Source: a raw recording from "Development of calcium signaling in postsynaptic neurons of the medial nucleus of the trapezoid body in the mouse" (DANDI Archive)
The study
The medial nucleus of the trapezoid body (MNTB) is an auditory brainstem relay of glycinergic neurons, each driven by a giant glutamatergic synapse, the calyx of Held. Calcium was imaged in slices from mice aged one day to three weeks, spanning hearing onset (about day 12), during receptor agonists or trains of electrical stimuli.

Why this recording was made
It is one of many, not selected for what it shows. NMDA, agonist of NMDA-type glutamate receptors, was applied to an MNTB slice from a postnatal day 14 mouse (sex unrecorded); dose and application times are not stored. Left: widefield GCaMP fluorescence (brighter when calcium rises), not bleach-corrected. Right: smoothed dF/F against the first 40 s, without background subtraction; dark grey is no change, black -5.6%, white +16.8%. Its rough linear bleaching correction uses the last 40 s, so slow changes are uncertain. Paired light and dark edges suggest tissue movement; slowly darkening cells may be bleaching; bands or uniform shifts may be optical. Motion is uncorrected, and widefield includes out-of-focus light. 199 frames, about 3 s apart, 0-595 s; pixels binned 3x3; scale unrecorded; orientation may be altered.

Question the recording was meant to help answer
How, if at all, does calcium in MNTB neurons change when NMDA is applied at this age, and how does this compare with other ages?

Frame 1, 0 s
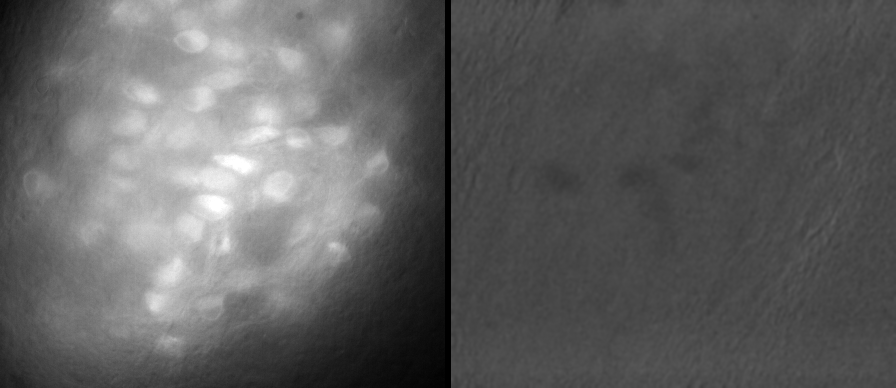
The MNTB's principal neurons are glycinergic inverters: each round soma is normally driven by one calyx of Held, whose glutamate opens fast AMPA receptors and slower, calcium-permeable NMDA receptors, and the neuron then inhibits other auditory nuclei with precise timing. In other work, NMDA currents at this synapse shrink around hearing onset, so at P14, about two days after it, bath NMDA asks how much of that calcium route remains. NMDA could load the soma directly, provided depolarization relieves the magnesium block, or indirectly through voltage-gated calcium channels and release from stores. Extrinsic buffers, pumps and mitochondria would oppose the rise.

The slice holds dozens of GCaMP-expressing somata, probably mostly principal neurons, packed among fibres and blurred deeper cells. Several show a bright rim around a dimmer centre, as expected when the indicator is excluded from the nucleus; others are filled throughout, which could reflect nuclear indicator, higher expression, higher calcium or poor health. Raw brightness alone cannot separate these.

The population sits near baseline, with dF/F almost flat. A few soma-sized, diffuse patches lie slightly below their own 40 s average, so calcium there may be about to rise spontaneously, probably in out-of-focus cells. No NMDA response is evident.

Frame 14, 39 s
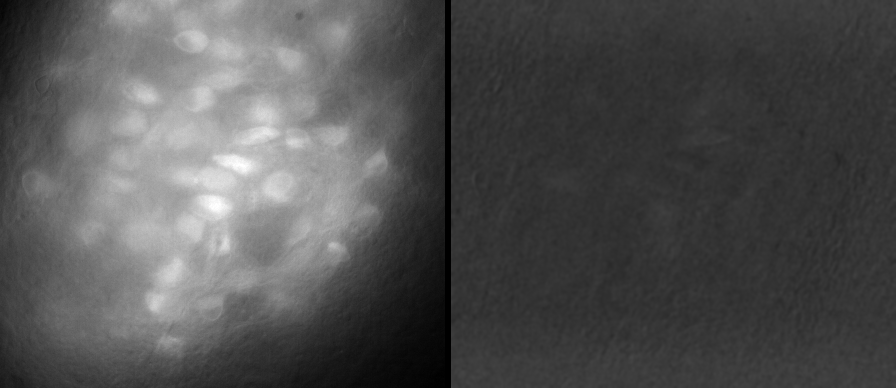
The MNTB neurons remain essentially at rest, and no population calcium rise marks an NMDA response. Somata keep the same raw brightness and the same rim or filled appearance, so neither widespread calcium loading nor obvious swelling is visible.

The few patches that began below their 40 s average fade into the background by about 12 s, and one or two are marginally above their surroundings by 27-39 s. This fits a slow upward drift of a percent or so better than the spontaneous transient I suggested earlier. A small calcium creep in a few cells is possible, but so is slight movement or refocusing, because the fine relief along the fibres fades mid-interval and returns as the tissue shifts.

The field-wide dimming late in the interval, with horizontal bands, crosses cells and neuropil alike and is probably optical rather than a shared fall in calcium. NMDA may not have arrived yet, so this quiet says nothing about receptor loss at P14.

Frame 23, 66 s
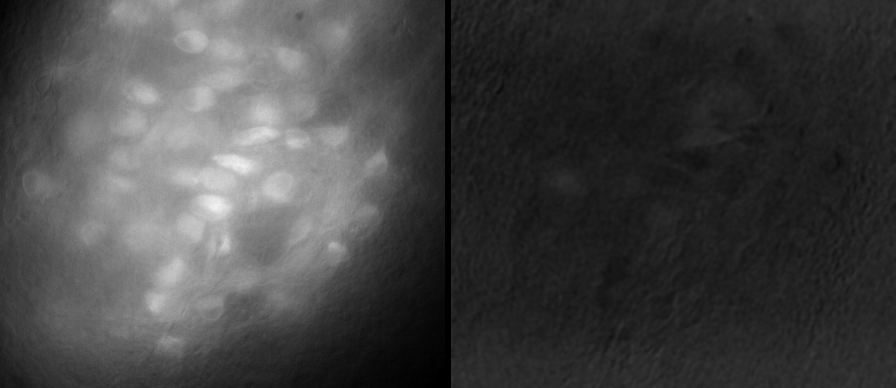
The MNTB population still shows no coordinated calcium rise; at most, one neuron is starting to depart from its neighbours. A dim, blurred soma at the edge of the main cell cluster stands out weakly from about 42 s and most clearly at 66 s, roughly 1-2% above its surroundings. Because the whole field has dimmed, its dF/F is still near or below its own baseline. This could be slow calcium entry through NMDA receptors or voltage-gated channels, spontaneous activity, or slower bleaching than in its neighbours. A second faint patch near a bright soma does not keep growing, which argues against a spreading response.

Dimming of a few percent affects cells and neuropil alike, so fading, illumination change or imperfect bleaching correction explains it better than calcium extrusion. Paired light and dark edges strengthen along elongated somata, indicating slight tissue movement or refocusing. Somata keep their shape, with no obvious swelling. Whether NMDA has reached them remains unknown.

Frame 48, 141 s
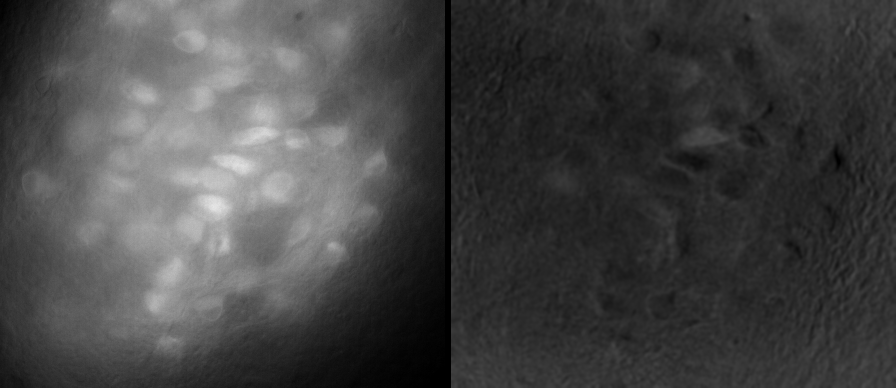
The MNTB population still mounts no shared calcium rise, but one elongated soma in the central cluster now separates gradually from its neighbours. Its signal persists from 66 s and strengthens most by 129-141 s, to only about 1% above its own baseline. This corrects my earlier remark that the patch beside a bright soma does not keep growing. Slow calcium entry is possible, but so are refocusing and slower bleaching.

Nearby somata diverge the other way: an adjacent elongated cell, a small cell and a round one darken by a few percent. The elongated cell pairs its dark body with a light edge, indicating displacement, whereas the round cell dims more evenly, as bleaching or defocus would produce; real calcium loss is less likely. Relief across cells and fibres sharpens after 117 s while the bleaching-corrected field recovers by a percent or so, pointing to slight tissue movement plus an optical or correction drift. The blurred soma I flagged earlier keeps a steady lead of about 1.5% over its surroundings, neither growing nor fading, so it carries a small stable offset rather than progressive calcium loading. Somata do not obviously swell, and NMDA's arrival remains unproven.

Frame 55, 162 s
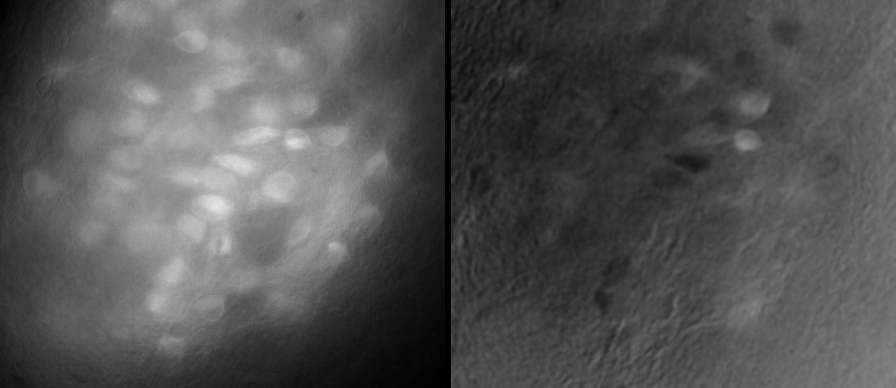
A calcium rise now enters the MNTB slice from one side, and the first neurons near that side respond sharply. Tissue toward the dim, cell-poor margin brightens by 2-3% between about 150 and 156 s while the opposite side has not moved; by 162 s roughly a third of the field has risen. An illumination change would reach everywhere at once, so a one-sided front fits agonist spreading through the tissue, seen mostly as blurred light from deeper GCaMP-expressing cells and processes. Scattered light and shifting relief make it less certain in the dimmest part.

Against this rising background two somata stand out. The rounder one starts by 153-156 s and climbs gradually; the small soma beside the elongated cell jumps by nearly 5% in one 3 s step to 159 s and reaches about 8% above its level just before. Both also brighten in raw fluorescence as whole somata, which displacement alone would not readily produce; the small cell had previously been darkening.

This is probably NMDA arriving, with depolarization relieving magnesium block and recruiting voltage-gated calcium channels; the stagger could reflect drug access, receptor content or excitability. The dark elongated cell and the far side stay quiet so far.

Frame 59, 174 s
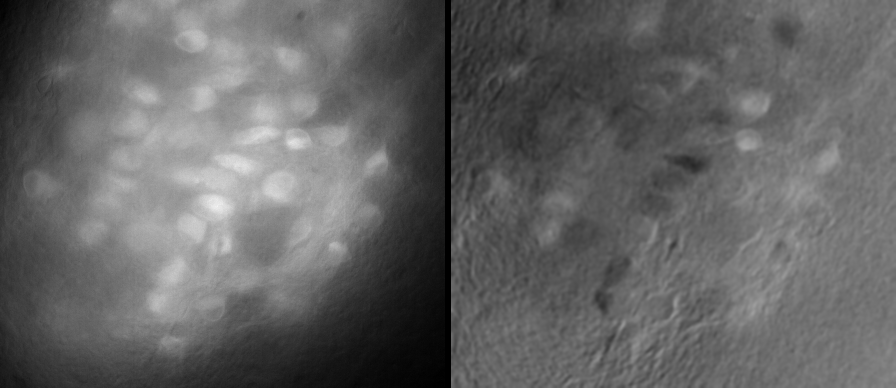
The calcium rise is sweeping across the MNTB and recruits neurons roughly as it reaches them, as expected while bath NMDA spreads and builds up. The share of the tissue lifted by more than 3% grows from about a third at 162 s to four fifths at 174 s, and the central tissue gains nearly 3%. The side that brightened first is already half risen before the far side has properly started, so this lift between cells is largely a travelling response, probably of out-of-focus somata and processes, rather than an optical drift.

Single cells ride on it. Two blurred somata across the cluster from the first responders emerge at about 165 s and climb to a few percent above their surroundings by 174 s, while another near the far margin follows from about 171 s. An angular soma on the opposite edge turns on steeply between 171 and 174 s, and brightens in raw fluorescence too. Excitation passing between neurons could contribute alongside drug arrival.

The first small responder still gains calcium signal; only its lead over the rising tissue slips a little, and its rounder neighbour holds its lead. Several somata stay darker than their surroundings, which need not mean calcium loss.

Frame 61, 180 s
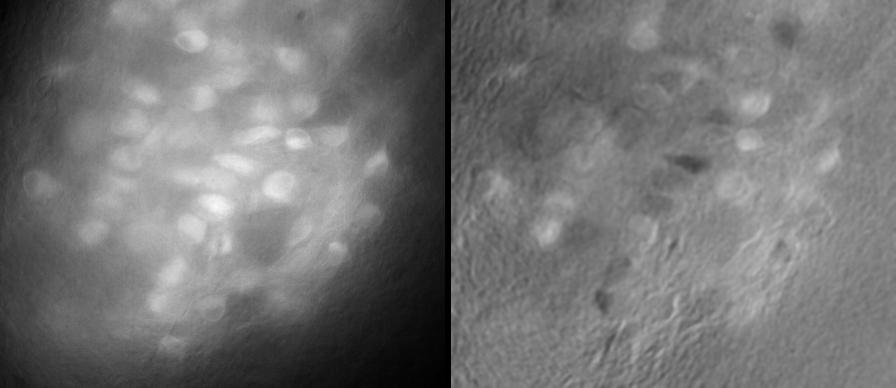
The whole MNTB field is now taking part: by 180 s practically all of the tissue has risen by more than 3%, and the central tissue gains another 2.5% in six seconds. The late-starting side is catching up, so the front has crossed the field and agonist probably now reaches cells throughout it.

Within this lift, well-focused somata in the main cluster add their own larger rises. A bright rimmed soma at the far end of the cluster begins by about 177 s and strengthens by 180 s. The large round soma near the centre, almost silent before, climbs by about 3% between 177 and 180 s and brightens in raw fluorescence too. Its signal is ring-like, as expected of cytosolic indicator around a nucleus; it does not prove entry at the membrane.

Earlier recruits keep rising with the tissue, but their lead no longer grows: one blurred soma still pulls ahead, whereas the angular soma slows after 177 s. Sustained elevation fits continuing agonist-driven entry opposed by clearance better than brief spontaneous transients, though NMDA timing is still inferred. The elongated dark cell brightens less than its surroundings, so much of its gain may be scattered light, and whether it responds cannot be told.

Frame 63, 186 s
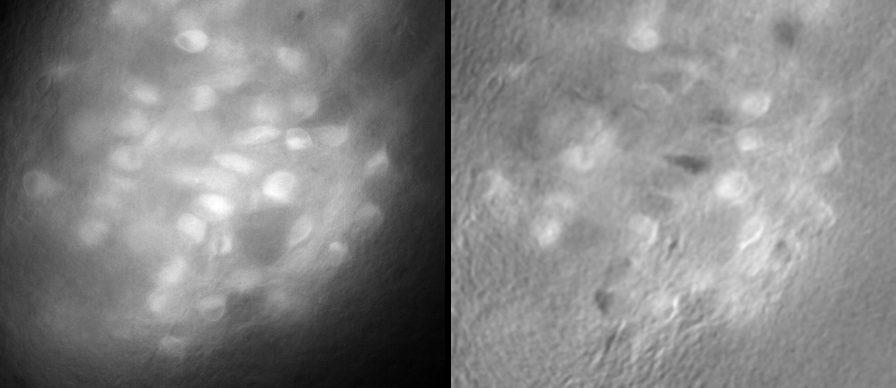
The MNTB response is now at its steepest, with calcium signal rising everywhere by nearly 3% in six seconds and individual neurons adding rises of different size and timing. The large round soma near the centre climbs fastest between 180 and 183 s, brightens in raw fluorescence too, and leads its surroundings by 4-5% by 186 s. The rimmed soma at the cluster's far end climbs more gradually. A blurred soma across the cluster is clear by 186 s, with a dimmer centre suggesting cytosolic indicator around a nucleus. An elongated soma beside the unlabelled gap and a faint rimmed one near the lower margin have also joined.

Steep onsets suggest that NMDA depolarization reaches a threshold, relieving magnesium block and recruiting voltage-gated calcium channels. That mechanism is a guess.

The angular edge soma hardly gains while the tissue around it catches up, so it now shows mainly as a bright edge; its calcium signal has levelled off rather than gone. The first responders likewise keep rising but lose some of their lead. The lift between cells had a travelling onset, so most of it is probably calcium in deeper cells and processes. The dark elongated cell brightens too, but less than its surroundings.

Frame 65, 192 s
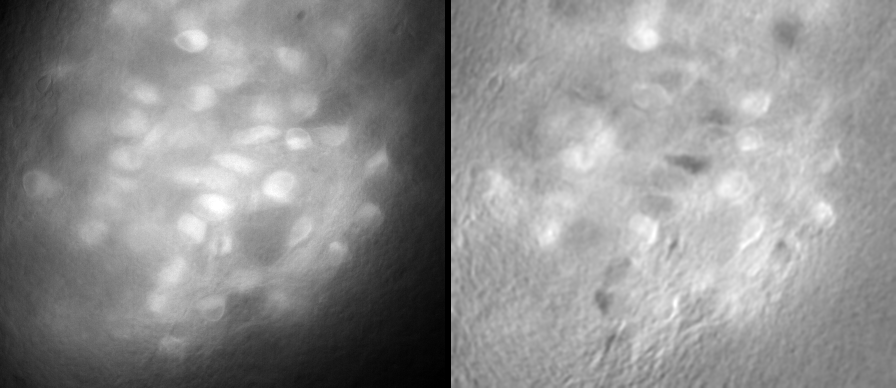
MNTB neurons are still loaded with calcium and the tissue as a whole keeps rising, but cells are now out of step. The large round soma near the centre stops gaining from about 186 s and plateaus some 14-15% above its pre-rise level; its contrast weakens because the surrounding tissue catches up, not because its calcium has dropped. The small first responder and the elongated soma beside the unlabelled gap gain a little while losing part of their lead, and the faint rimmed soma near the lower margin levels off.

Meanwhile the rimmed soma at the cluster's far end keeps climbing, a soma on the edge near the angular cell fills in from a bright rim by 189-192 s, and a blurred patch beside the ring-like deep soma strengthens, probably a deeper neighbour.

A plateau in the earlier cells while others load suggests that clearance balances entry there, as receptors desensitize or calcium channels inactivate; indicator saturation is unlikely to explain it at such modest brightness, but cannot be excluded. The lift between cells continues on the late-starting side, as a spreading response would. The dark elongated cell rises less than its surroundings.

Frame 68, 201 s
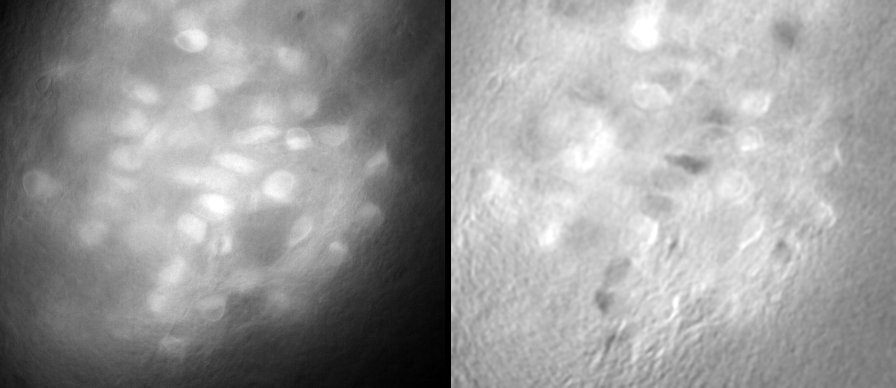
The MNTB response is reaching its overall peak: central tissue is about 13% above its pre-rise level by 201 s, and the side that started first crests before the opposite side. Single neurons peak at different moments. A well-focused soma between the far-end rimmed cell and the blurred deep pair, previously only a faint ring, pulls ahead of its surroundings from about 198 s. The far-end rimmed soma and the deep pair are still gaining slightly, with glow on the rimmed cell's outer side that is probably a deeper neighbour.

The edge soma beside the angular cell, by contrast, already falls from about 192 s, by roughly 2%, and shrinks to a bright rim. The large round soma near the centre holds its plateau but merges with its surroundings, leaving a weak ring. One cell recovering while others still load argues against uniform washout and suggests drug access, receptor content or clearance differs between cells; residual rims may be cytosolic indicator or slight displacement.

Because the lift spans somata and the tissue between them, widefield cannot assign it to focused neurons; much probably comes from deeper cells and processes. The dark elongated cell rises too, but still less than its surroundings.

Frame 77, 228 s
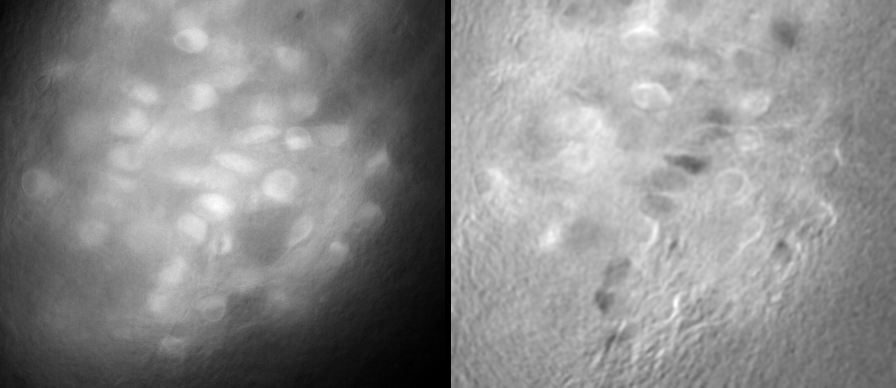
Calcium clearance now begins to overtake entry across the MNTB, but most of the response is still present. The central tissue has lost only about a seventh of its rise by 228 s, and the last side to respond crests near 207-210 s before joining the decline. No new cell clearly joins.

The far-end rimmed soma loses about half its lead over its surroundings and changes from a filled body to a one-sided bright edge. The soma that filled last peaks near 210 s, then fades more slowly to a rim. In the deep pair the lower cell falls while the upper one holds, so the two begin to separate into faint rings. One blurred soma across the cluster remains comparatively bright. Receptor desensitization, channel inactivation or the start of washout would all look like this slow, shared decline.

The large round soma keeps a thin, nearly complete ring. Residual cytosolic calcium could produce it, as could slight swelling from ion and water entry. The tissue has also begun to spread, landmarks moving apart by about 0.4% since the rise began, so one-sided edges partly mark displaced cell borders. The dark elongated cell's further darkening may be bleaching.

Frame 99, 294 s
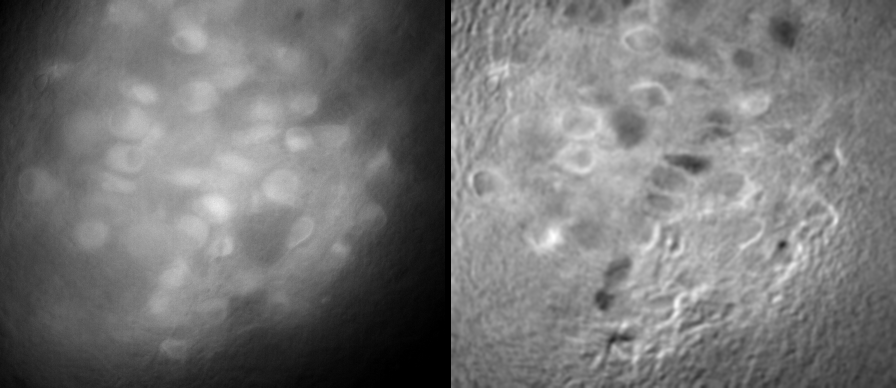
The MNTB stays well above rest through this interval while its tissue changes shape. About three quarters of the field-wide rise remains at 294 s. The decline pauses: signal dips to about 246 s, recovers by roughly 1% to 264 s, then falls again. This rebound is simultaneous everywhere and no larger where the response was larger, so an illumination or focus change is likelier than a second wave of calcium entry.

The tissue is now spreading outward, by a further 0.8% or so in both directions since 228 s. Swelling of NMDA-treated cells could push it outward, although a slice relaxing or drifting through focus could also contribute. The blurred deep pair resolves into two rings, with darker centres in raw fluorescence too, and the large round soma's interior falls below its surroundings while its rim becomes uneven. These outlines therefore reflect moving cell edges and focus as well as calcium.

A blurred, previously inconspicuous soma beside the upper ring darkens from about 270 s and deepens steadily to 294 s, having risen only with the tissue around it. Defocus or displacement is likely; indicator loss or dilution is possible. One blurred soma across the cluster keeps its lead, suggesting slower clearance there or better focus.

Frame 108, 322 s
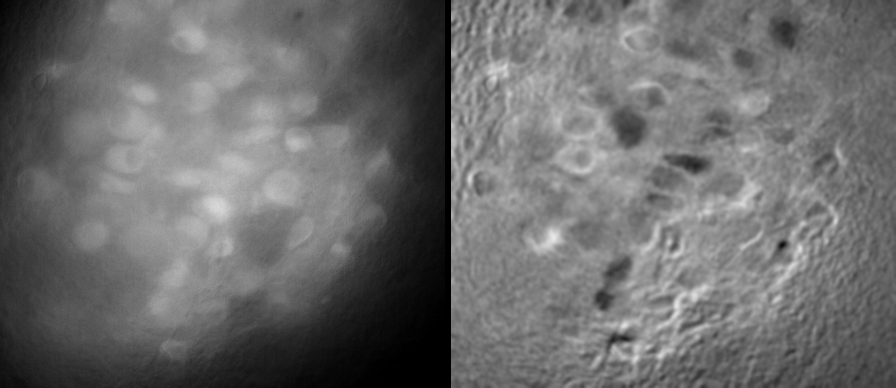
The MNTB neurons are in slow recovery, with no new recruitment. The tissue-wide calcium signal falls from about three quarters to nearer half of its peak rise by 322 s, most where the response was largest, as clearance would produce; bleaching and small optical steps add to it. In the deep pair, the upper ring fades toward its surroundings while the lower cell holds a brighter rim around a dark centre, so any remaining calcium elevation is uneven between neighbours. The blurred soma that had stayed bright across the cluster declines with the tissue but keeps its lead.

The soma beside the upper ring continues to darken across its whole body, partly with the field, and a fainter patch next to it begins to darken too. Neither shows a paired light edge, so slow defocus of a deeper cell, or indicator loss or dilution in a swelling or damaged one, explains them better than sideways displacement alone. Falling calcium alone cannot be inferred.

The tissue is still spreading outward, by roughly another 0.3%, so cells continue to shift and refocus during this decline. Washout remains unproven.

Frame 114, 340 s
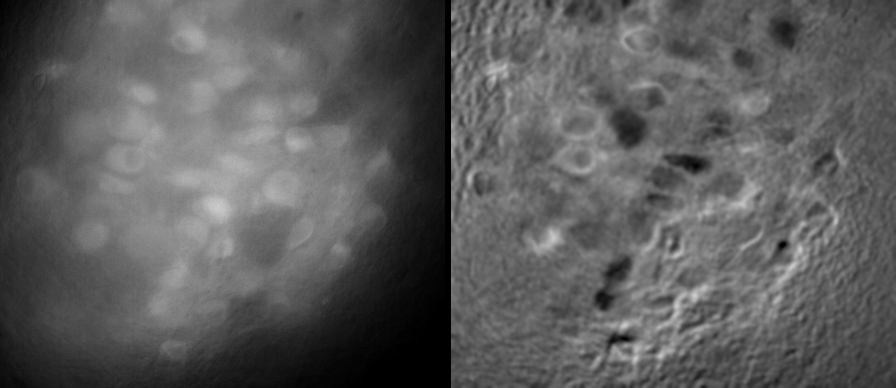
The MNTB neurons continue to recover, with no renewed recruitment, and the tissue-wide calcium signal drops from about half to two fifths of its peak rise by 340 s. The fall is shared by cells and fibres, but it is larger in regions that had responded more, unlike the brief illumination dips that hit everywhere equally. Waning calcium in focused and deeper cells is therefore probably part of it, as pumps and mitochondria clear the load, with bleaching and optical drift adding to it. Nothing shows calcium falling below rest.

The lower cell of the ring-like pair keeps its dim centre, but its rim loses a little contrast, while the upper ring fades further toward its surroundings; the rims may partly reflect a changed cell outline or focus. The brightest remaining patch, on a soma across the cluster, weakens with the tissue and stays lopsided, so sustained calcium there cannot be cleanly separated from displacement.

The dark soma beside the upper ring holds its shape and deepens no more than the field does. That stability gives no new support for progressive indicator loss or swelling of that cell.

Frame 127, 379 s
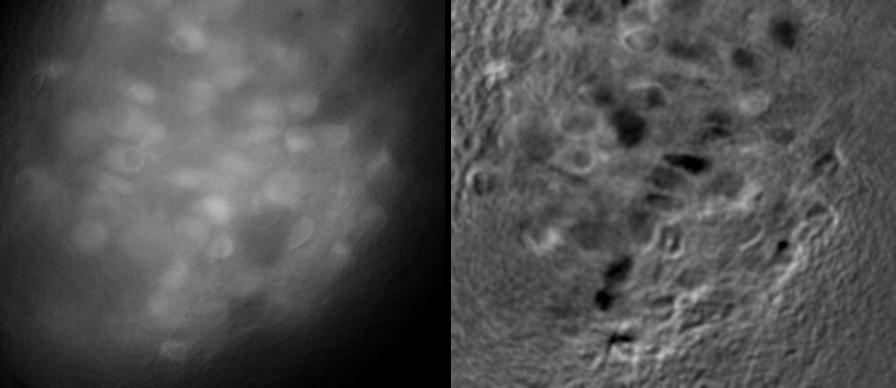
The MNTB's recovery takes one last quick step and then flattens into a slow tail; no cell starts a new calcium rise. Between about 336 and 345 s the tissue-wide signal loses another 2%, and nearly all of that loss persists: only a few tenths of a percent return by 348-351 s. The step is somewhat larger where the response had been larger, so the end of the calcium elevation may contribute, but its abruptness and near-uniformity also fit a focus or illumination change. Afterward the signal barely declines, near a quarter of its peak rise, and bleaching correction makes that residue uncertain.

The last bright soma across the cluster keeps fading in small steps and is now little more than a crescent along one side. A crescent is a poor match for calcium spread through a whole cytoplasm, so late clearance plus a shifted cell edge is more likely than continued entry. The ring-like pair keeps its dim centres while its rims lose a little contrast.

The tissue continues to spread outward by about another 0.3%. The dark somata hold their outlines and deepen only slightly, with no spread to neighbours that would indicate progressive damage. Washout and desensitization remain indistinguishable.

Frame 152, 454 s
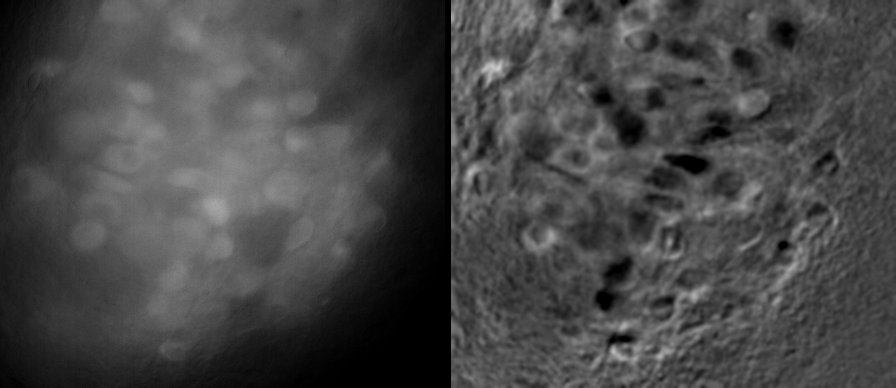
The MNTB neurons show no convincing new calcium rise; the tissue-wide signal only creeps down, and what changes is where each cell lies and how sharply it is seen. The tissue keeps spreading outward by about 0.5% in both directions, with cells at the less crowded edge moving most, so it is probably swelling or settling slowly through the focal plane.

Across the cluster, one lopsided bright soma gradually opens into a ring, while the rounder early responder becomes more evenly filled and keeps a lead of about 3% over its surroundings. Sharper outlines in raw fluorescence favour refocus over renewed entry, though a small lasting calcium offset in the round cell cannot be excluded.

The lower cell of the ring-like pair keeps its rim while its dark centre narrows, and a dark line along its flank strengthens from about 391 to 430 s, probably a shifted process or cell border. Persistent rims therefore say little about residual calcium. The small patch beside the dark soma deepens until about 430 s, whereas the soma itself barely changes; defocus or indicator loss remains possible. Responders do not re-enter, but NMDA's continued presence is unresolved.

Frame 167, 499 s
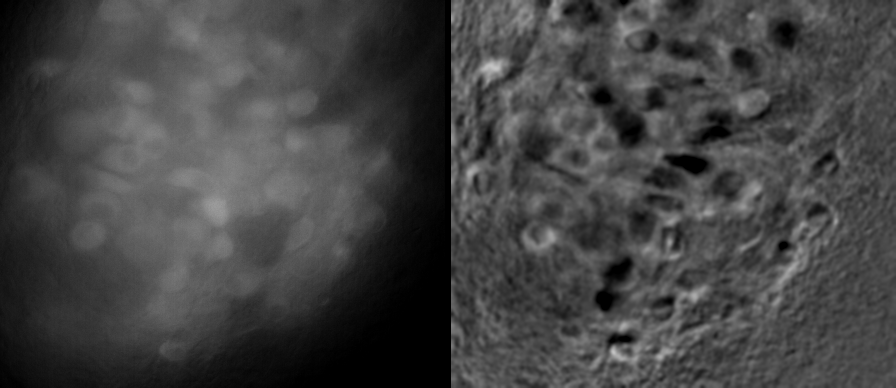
The MNTB neurons are quiet: no soma starts a calcium rise, no earlier responder re-enters, and the tissue-wide signal is nearly flat. Rims, crescents and dark bodies keep nearly the same contrast from 454 to 499 s. The tissue is not quite still, however. It continues to spread outward by about another 0.3-0.4%, more slowly than during the decline, so swelling or slow settling has eased rather than stopped. A nearly fixed pattern that shifts slowly is better explained by lasting changes in cell outline and focus since the baseline period than by calcium still being cleared, although a stable calcium offset in a few cells cannot be excluded.

Brief dimming between about 478 and 490 s is mostly confined to bands that cross cells and neuropil alike and is gone by 493 s, so it is optical. The dark somata neither enlarge nor recruit neighbours, giving no sign of spreading damage.

This renewed quiet resembles the first 150 s and makes the tissue-wide rise that began there look like one discrete episode, probably NMDA-evoked. Whether it ended by washout or desensitization remains open.

